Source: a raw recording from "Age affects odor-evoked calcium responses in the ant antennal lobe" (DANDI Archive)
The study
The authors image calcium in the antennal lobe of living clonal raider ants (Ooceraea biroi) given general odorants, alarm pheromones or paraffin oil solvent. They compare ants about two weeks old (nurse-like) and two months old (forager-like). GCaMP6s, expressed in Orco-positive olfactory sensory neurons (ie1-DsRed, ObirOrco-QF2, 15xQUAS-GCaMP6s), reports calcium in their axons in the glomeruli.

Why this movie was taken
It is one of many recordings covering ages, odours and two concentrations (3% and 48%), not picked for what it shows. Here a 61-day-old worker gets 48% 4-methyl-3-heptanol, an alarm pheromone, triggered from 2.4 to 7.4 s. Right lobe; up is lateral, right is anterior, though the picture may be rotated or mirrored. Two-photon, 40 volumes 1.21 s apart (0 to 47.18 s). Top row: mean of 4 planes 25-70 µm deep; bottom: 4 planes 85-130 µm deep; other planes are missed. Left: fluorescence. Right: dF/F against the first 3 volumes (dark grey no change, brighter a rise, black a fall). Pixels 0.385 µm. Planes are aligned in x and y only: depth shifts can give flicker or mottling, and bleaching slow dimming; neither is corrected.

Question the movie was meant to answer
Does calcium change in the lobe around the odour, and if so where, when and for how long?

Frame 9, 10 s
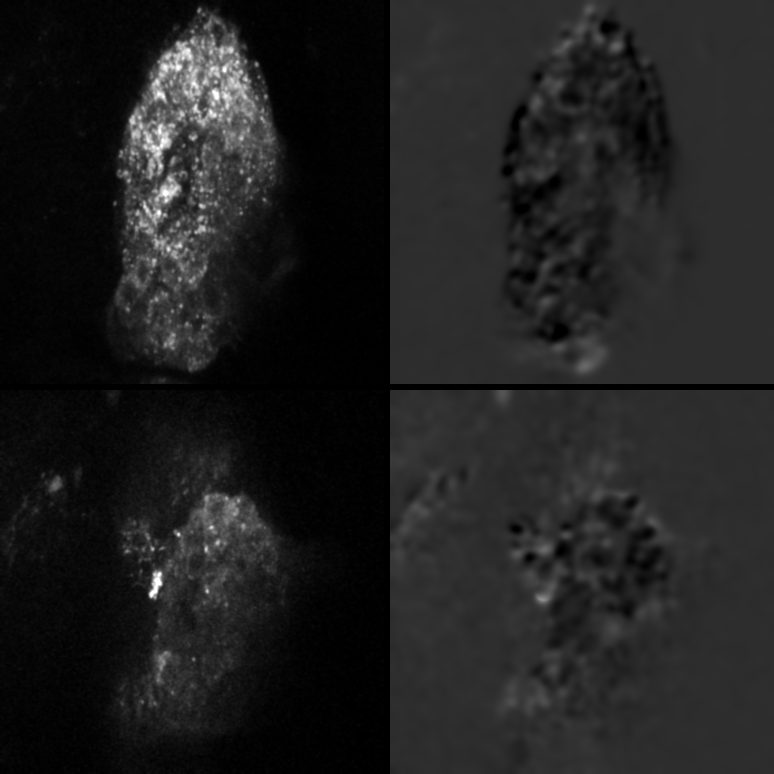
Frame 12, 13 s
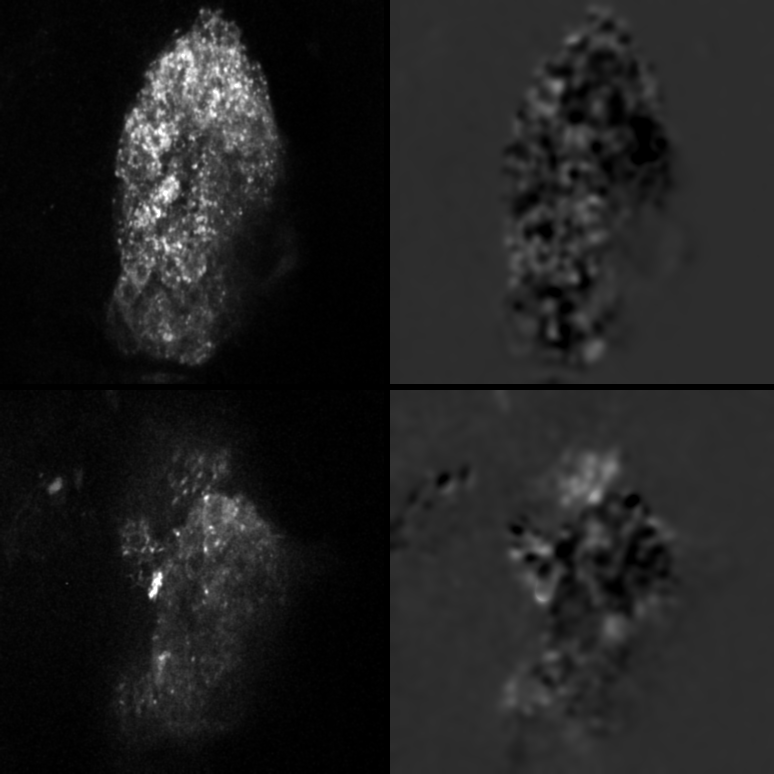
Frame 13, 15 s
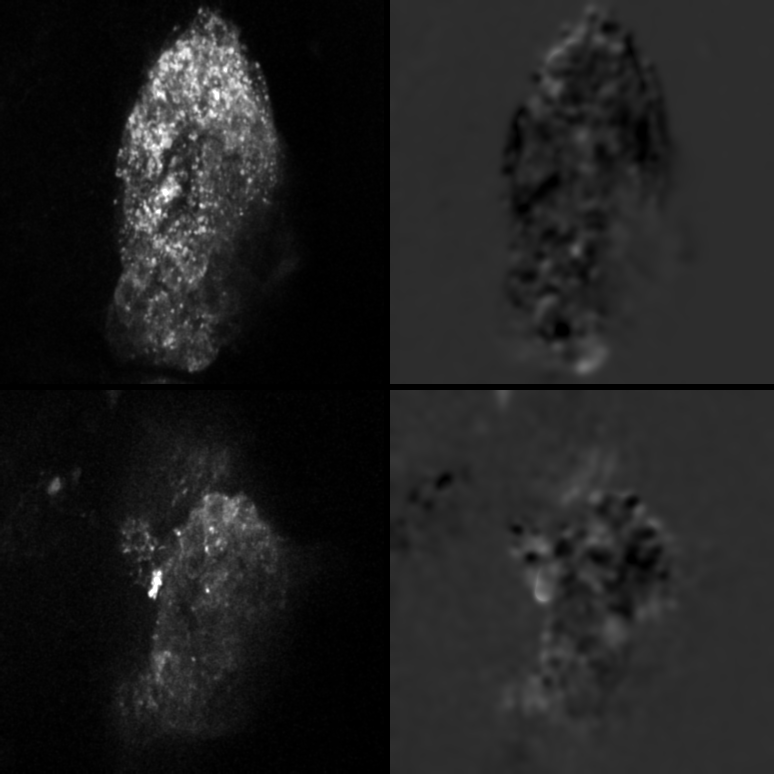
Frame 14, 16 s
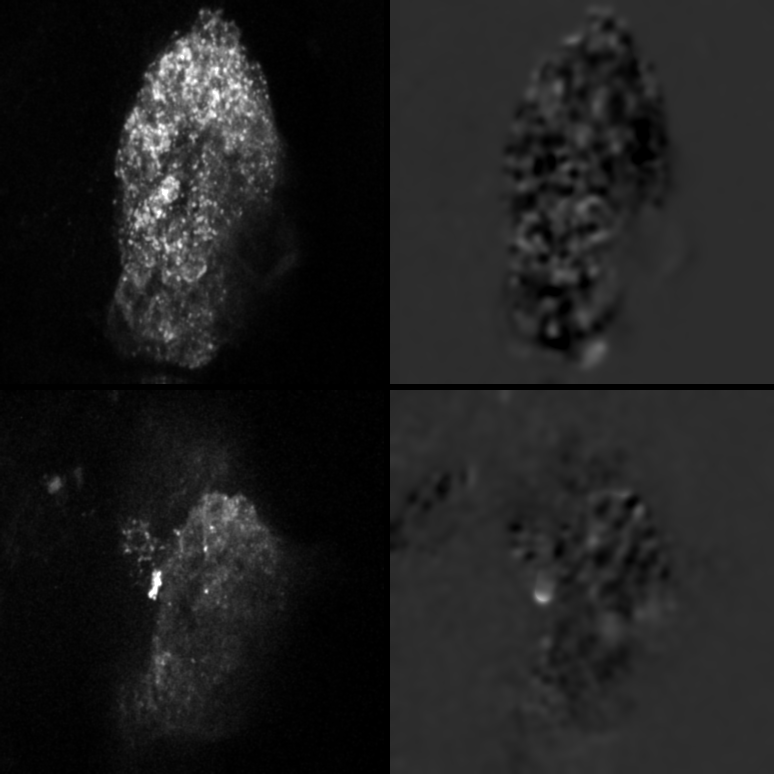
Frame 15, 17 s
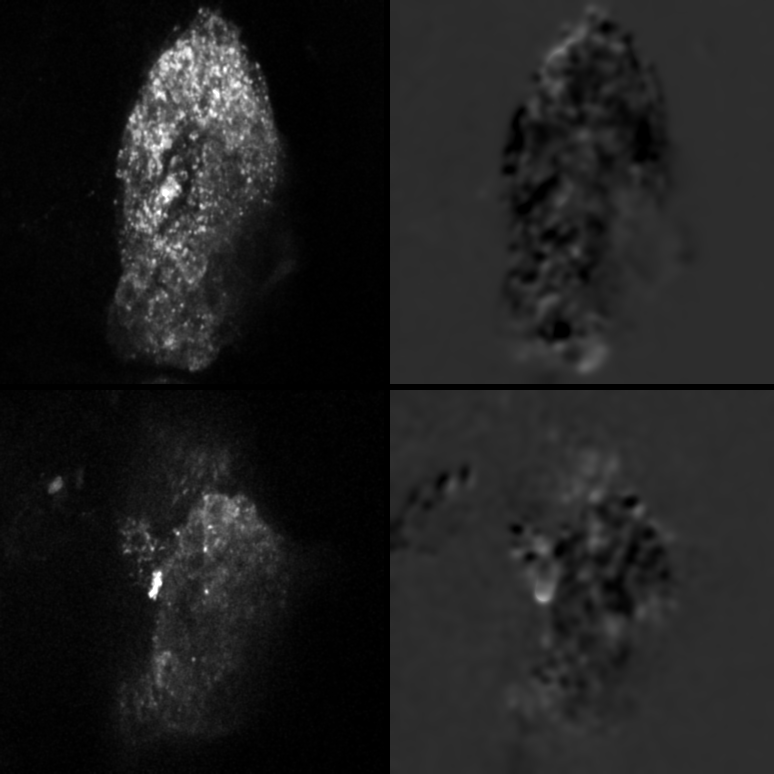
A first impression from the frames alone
Weak, late and very long sensory input to one, perhaps two, glomeruli after an alarm pheromone. Seen: according to the notes, the spot rises from about 7 s, as the 5 s pulse ends. It stays about 30-65% above its surroundings from 10 to 36 s, drops at 38 s and is 13% above them at 47 s. It keeps its place while neighbouring tissue flickers. The edge patch loses most of its rise by 31 s, earlier than the main spot, so the two may have different kinetics. Knowledge: GCaMP6s decay over a few seconds would not alone explain about 30 s. Inference: odour may linger on the antenna, receptors or axons may keep firing, or calcium may clear slowly. The same ant gives a stronger pair of rises at the matching places in another recording with this pheromone, so trial-to-trial gain or adaptation is a further question. The contrast with surroundings is inflated because the surrounding neuropil dims.

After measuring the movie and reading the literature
Alarm odour gives a slow, long glomerulus signal
After a five-second puff of an alarm pheromone, calcium in a small deep spot at the front of an ant's smell centre rises as the puff ends and stays up for about 30 seconds; all five recordings of this pheromone that were opened (four ants) show such a spot, the one isopropanol recording does not, and the source study already plots responses of this kind.

No solvent trial, single-plane data, odour measurement or spike recording was available. Odour specificity therefore rests on one isopropanol recording, and the reason for the long duration is untested.

The first reader saw a small deep, anterior spot that brightens as the pheromone pulse ends and stays bright for half a minute. It is there. Its own fluorescence turns positive at 7.3 s and stays mostly 20-45% up, with one peak of 66%, until about 36 s. The surroundings dim by about a fifth, so the reader's ratio overstates the rise.

Alone, this movie would not convince. Brain movement in depth makes brightness changes as large: after depth correction a bright body and the lateral tuft also stand out, and the isopropanol control reaches 37% at its worst place. Two things make a real response likely. First, 5 of 5 recordings of 4-methyl-3-heptanol, from four ants, have a late, long rise at an anterior deep spot, starting at 6.0 or 7.3 s, and 1 of 1 isopropanol recording has none. In this ant's other trial the spots sit where registration predicts; in the other three ants they were picked by eye. Second, depth changes learned from the isopropanol trial of the same ant predict no rise at the spot (-2%), leaving +38%, while the same procedure on isopropanol gives +3%.

Each displayed panel is a mean of four planes 15 µm apart, aligned only sideways. Such averaging can make mottling and dilute a glomerulus, and it could have produced the sudden fall at 38 s, which coincides with a whole-lobe change. It does not readily explain a recurring late rise in five recordings. The clip is the whole recording, so excerpting is not a concern; recordings where the signal persists at the end have an unknown duration.

The claim that the edge patch ends earlier is not supported: after correction it outlasts the spot, and the order varies among recordings.

The likely biology, inferred, is sensory-axon activity in an alarm-pheromone glomerulus the authors study. The late start partly reflects delivery, with a 3 s delay reported. Lingering odour with slow calcium decay seems likeliest for the duration; continued firing is possible.

The nearest paper is the source itself, PMC11265976. Its Figure 3 captions describe time series for these glomeruli at this concentration, and it integrates to volume 40. It does not put the duration for this pheromone into words in the Results. Stimulus-outlasting calcium in sensory axons is known in Drosophila (PMC5960692). What remains is single-trial detail, not a new phenomenon.

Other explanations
1. Depth motion. For: residuals as large occur at a bright body and the tuft, and up to 37% within isopropanol; peaks and the drop at 38 s coincide with whole-lobe changes. Against: 5 of 5 pheromone movies, registered position in the same ant, depth prediction -2% and isopropanol self-control +3% at the spot. About 12% as the whole cause; about 60% as part of the sudden end.

2. Bleaching of surroundings only. Against: the spot's own raw dF/F averages +27 to +38% over 8-36 s. Under 3%, but it inflates the ratio.

3. Air or solvent response. Against: 1 of 1 isopropanol trial is flat there. No solvent trial, so not excluded; about 3%.

4. Lingering odour, sustained firing or slow calcium clearance. Untested and not separable here; isopropanol gave no fast response at this glomerulus to calibrate delivery.

5. Adaptation between this ant's two trials. Only 2 trials, imaged about 23 px apart and at different brightness; the paper re-calibrated position, power and gain. Focus difference is simpler; adaptation about 20%, untested.

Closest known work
Nearest: PMC11265976 (opened): same data, pheromone, ages, and whole-trial time series of responding glomeruli. Left over: single-trial detail and an explicit statement of about 30 s duration; nothing new in kind.

PMC5960692 (opened in part): Drosophila receptor neuron axons with 'prolonged' calcium outlasting a 10 s odour. Same: stimulus-outlasting calcium in sensory axons in glomeruli. Differs: fly, general odorants, GCaMP1.3.

Earlier 90-day-old ant study cited as reference 18, which named PGb and PGa: not opened (recalled id not in the collection; not found by search).

PMC11449909 (search opening only): moth pheromone receptor neurons encode stimulus duration when pulses are sharp.

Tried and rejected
Same-movie component regression: main step falls to 1%, but the components explain 84% of the step; too confounded to decide. Replaced by cross-recording prediction and its isopropanol self-control.

'Larger than all 427 control patches': kept only as a first result, because the wider blind grid found 8 of the 22 highest places outside the spot and edge patch.

Earlier end of the edge patch: rejected as stated. In the same ant's other trial the edge spot does fade first (30 s against 45 s); in 16037860 28 against 30 s; in 16045846 it fades later (46 against 40 s); in 16042975 neither falls below half. So 2 of 5 movies fit (one by a small margin), and the main one fits at some edge positions only before correction.

Same glomerulus across ants: not registered. Ant 16042975 has a further strong response at about (200,175) that the other pheromone movies do not match.

Shallow planes: maxima scattered, not pursued.

